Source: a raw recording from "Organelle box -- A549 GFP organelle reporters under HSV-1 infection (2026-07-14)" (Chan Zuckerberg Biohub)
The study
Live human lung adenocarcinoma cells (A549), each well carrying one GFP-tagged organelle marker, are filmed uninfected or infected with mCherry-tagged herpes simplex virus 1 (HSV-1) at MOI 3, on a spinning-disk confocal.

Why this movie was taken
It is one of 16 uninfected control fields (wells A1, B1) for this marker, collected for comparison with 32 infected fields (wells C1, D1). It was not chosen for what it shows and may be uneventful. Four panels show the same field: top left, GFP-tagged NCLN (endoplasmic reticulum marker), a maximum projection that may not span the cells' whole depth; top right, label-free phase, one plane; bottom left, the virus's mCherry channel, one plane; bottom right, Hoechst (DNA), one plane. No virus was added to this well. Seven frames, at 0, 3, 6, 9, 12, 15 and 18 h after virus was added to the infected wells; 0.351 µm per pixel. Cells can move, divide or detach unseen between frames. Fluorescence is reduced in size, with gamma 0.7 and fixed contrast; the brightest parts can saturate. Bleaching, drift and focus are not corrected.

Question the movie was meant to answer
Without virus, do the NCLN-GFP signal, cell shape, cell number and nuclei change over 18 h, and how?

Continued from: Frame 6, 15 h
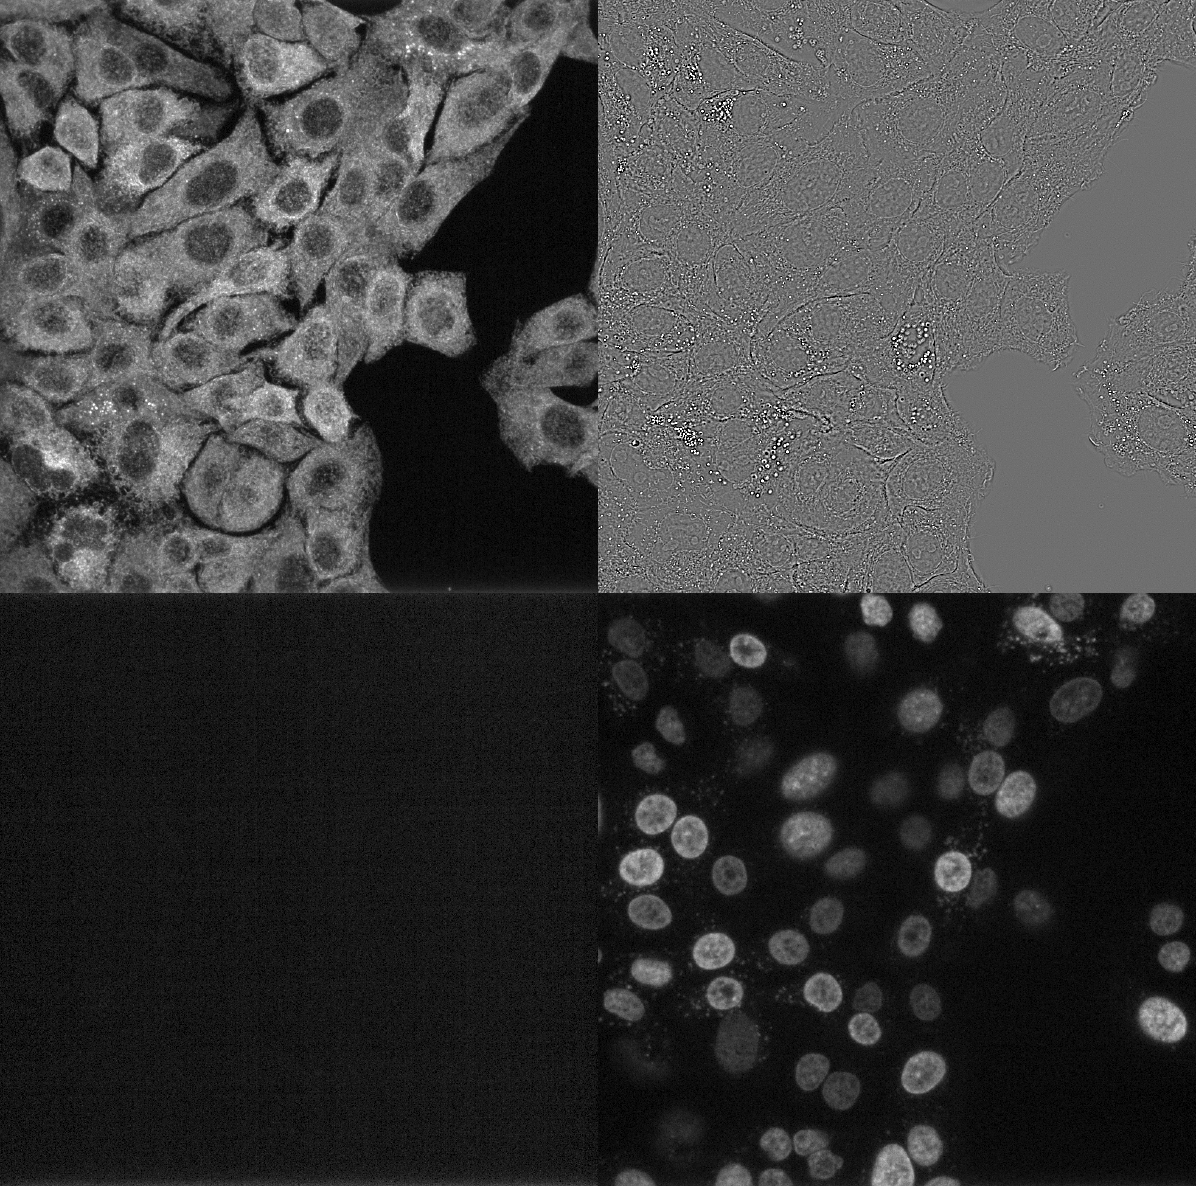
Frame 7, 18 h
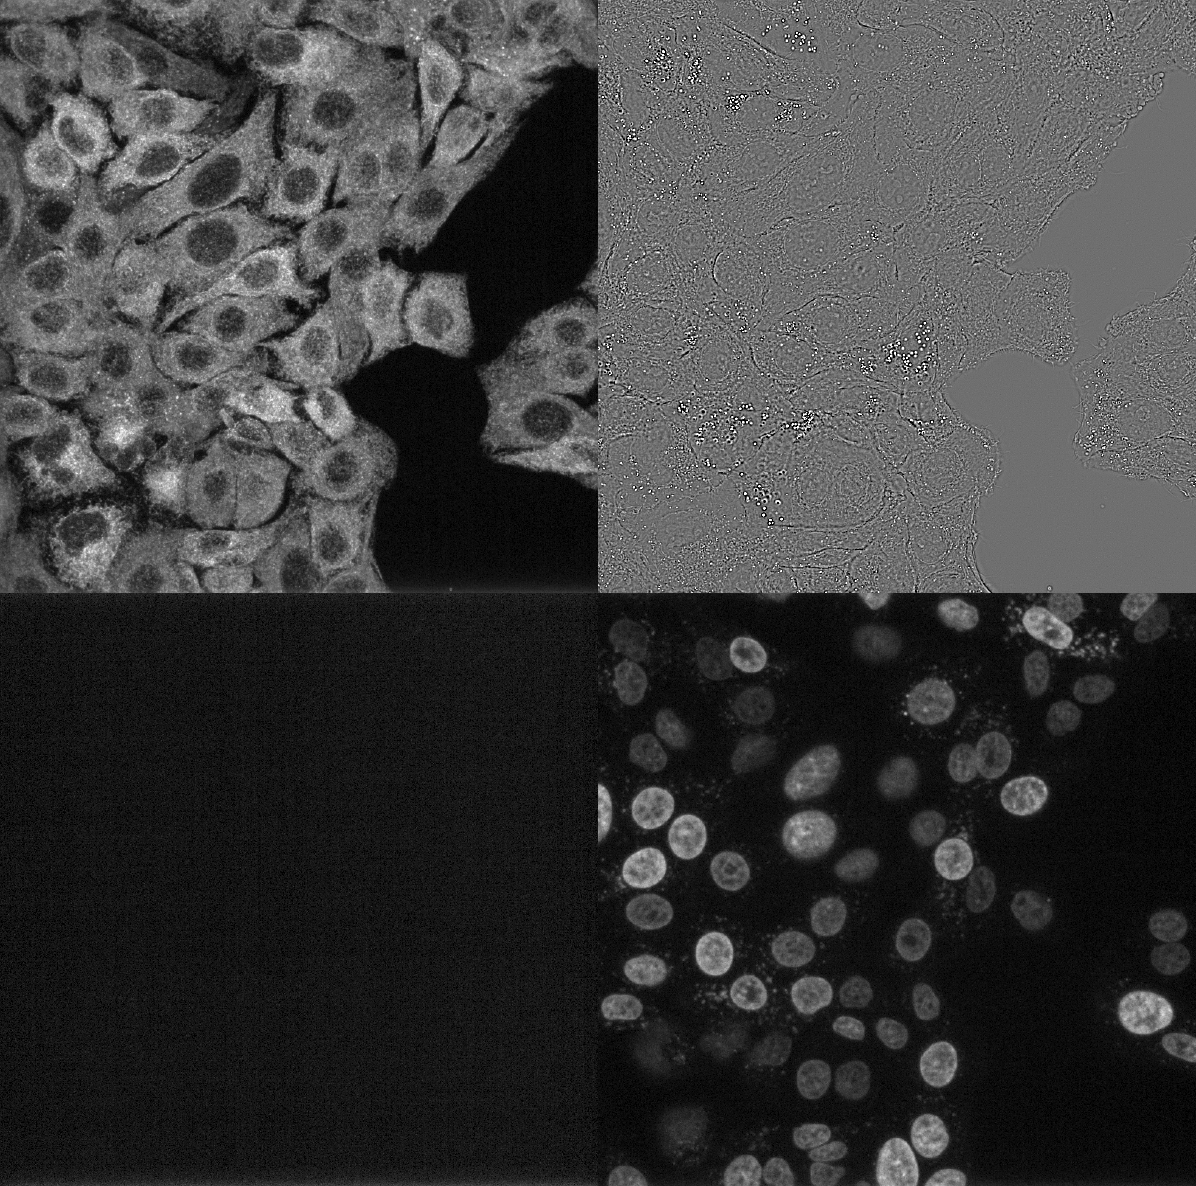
The large-nucleus cell beside the 3 h pair has probably divided. Where one nucleus of more than 400 µm² lay, Hoechst shows two smaller, faint nuclei, one of them lobed, and NCLN shows several small gaps between two bright patches, probably one patch per daughter. This resembles the earlier lower-left division. In both lineages the mother's nucleus was large, and lobed or notched in earlier frames, beside bright NCLN. The irregular shape therefore seems to run through these cells, perhaps because they are polyploid. Uneven segregation could contribute, but no mitosis was caught here, and cell damage is less likely but not excluded.

Other divisions look orderly. The compact upper-left daughters have spread and regained NCLN gaps, and two smaller nuclei replace one near the upper-right edge. In the 3 h pair, a straight boundary separates two nucleated cells, arguing against fusion and lasting engulfment. The right-hand island closes its internal gap as an elongated cell enters from below.

Without virus, over 18 h cells multiply, spread and then crowd, covering about 81% of the field instead of 60%, and nuclei remain mostly oval. NCLN signal per unit of cell area ends about a quarter lower, while its total over the field is nearly unchanged, as expected mainly from flattening cells, although bleaching may contribute. mCherry stays blank.

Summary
In these uninfected A549 cells, NCLN-GFP reports an ER that is continuous with the nuclear envelope and follows each cell through division. At 0 h, interphase cells have ER out to their margins and mostly clear nuclear gaps; two lower-left cells already have large, lobed nuclei beside bright NCLN. By 3 h, compact cells are flattening into open substrate and one has probably divided. At 6 h, a metaphase cell rounds up on probable retraction fibres, with ER throughout it, and a telophase pair shares the ER about equally. By 9 h those daughters have spread and regained nuclear gaps, while one of the lobed-nucleus cells is in anaphase. Its probable daughters again have lobed nuclei at 12 h and stay irregular. Cells caught mid-division elsewhere at 12 h have re-formed oval nuclei by 15 h. At 18 h, the second large-nucleus cell has been replaced by two faint nuclei between bright NCLN patches. Throughout, edge cells migrate and the patch grows into much of the gap, consistent with nutrients and free space supporting growth.

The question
Partly to clearly. Nuclei rise from about forty-five at 0 h to about seventy at 18 h, mostly through division, though cells entering and leaving the field make this approximate. Cells flatten, migrate and crowd, covering 60% of the field at first and 81% at the end, and round up temporarily for mitosis (6, 9 and 12 h). Nuclei mostly stay smooth and oval, and their median area falls from about 197 to 164 µm² as daughters accumulate; the exceptions are at lower left, from 0 h onward. NCLN shows no collapse: its mean over cell area falls about 24%, but its total over the field changes by less than 5% between 0 and 18 h, and it becomes more even between cells. Two other control fields fall by about 15 and 26%. Flattening probably explains much of this, but bleaching is not excluded, and a maximum projection does not measure total protein. In one infected field, by contrast, NCLN falls by about half and cell cover shrinks from 52 to 30%. Hoechst in nuclei dims by about 40%, as in the other controls. mCherry stays blank. Three-hour gaps hide most mitoses. Comparing 0 with 18 h gives the overall answer; 6 and 9 h explain it.

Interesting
1. Two lower-left cells with large nuclei gave daughters with lobed or multiple nuclear gaps beside bright NCLN (9–12 h and 15–18 h). Both mothers had lobed or notched nuclei and bright NCLN from 0 h, so the irregularity precedes these divisions and may be a lasting, perhaps polyploid, state; missegregation could add to it. Moderately sure for the first lineage, less for the second, where no mitosis was caught. Filming H2B and lamin B1 reporters every few minutes, with DNA content measured, would test this.

2. The 3 h pair stays in one rounded outline until 18 h, while other daughters spread within 3 h. Confinement by neighbours or stacking could explain it. The persistence is clear; the cause is not. Z-stacks with a membrane dye and E-cadherin staining, or ablating neighbours, would separate these.

3. In the migrating top cell, NCLN puncta and Hoechst dots occur in the same cytoplasm from 0 h, but coincide only weakly, and other cells have Hoechst dots alone. They may be separate vesicles, or ER protein in lysosomes or lamellar-body-like vesicles. Low confidence: one channel is a projection and the other a single plane, acid can quench GFP, and autofluorescence is possible. LAMP1 or LysoTracker co-imaging, bafilomycin treatment and untagged cells would test it.

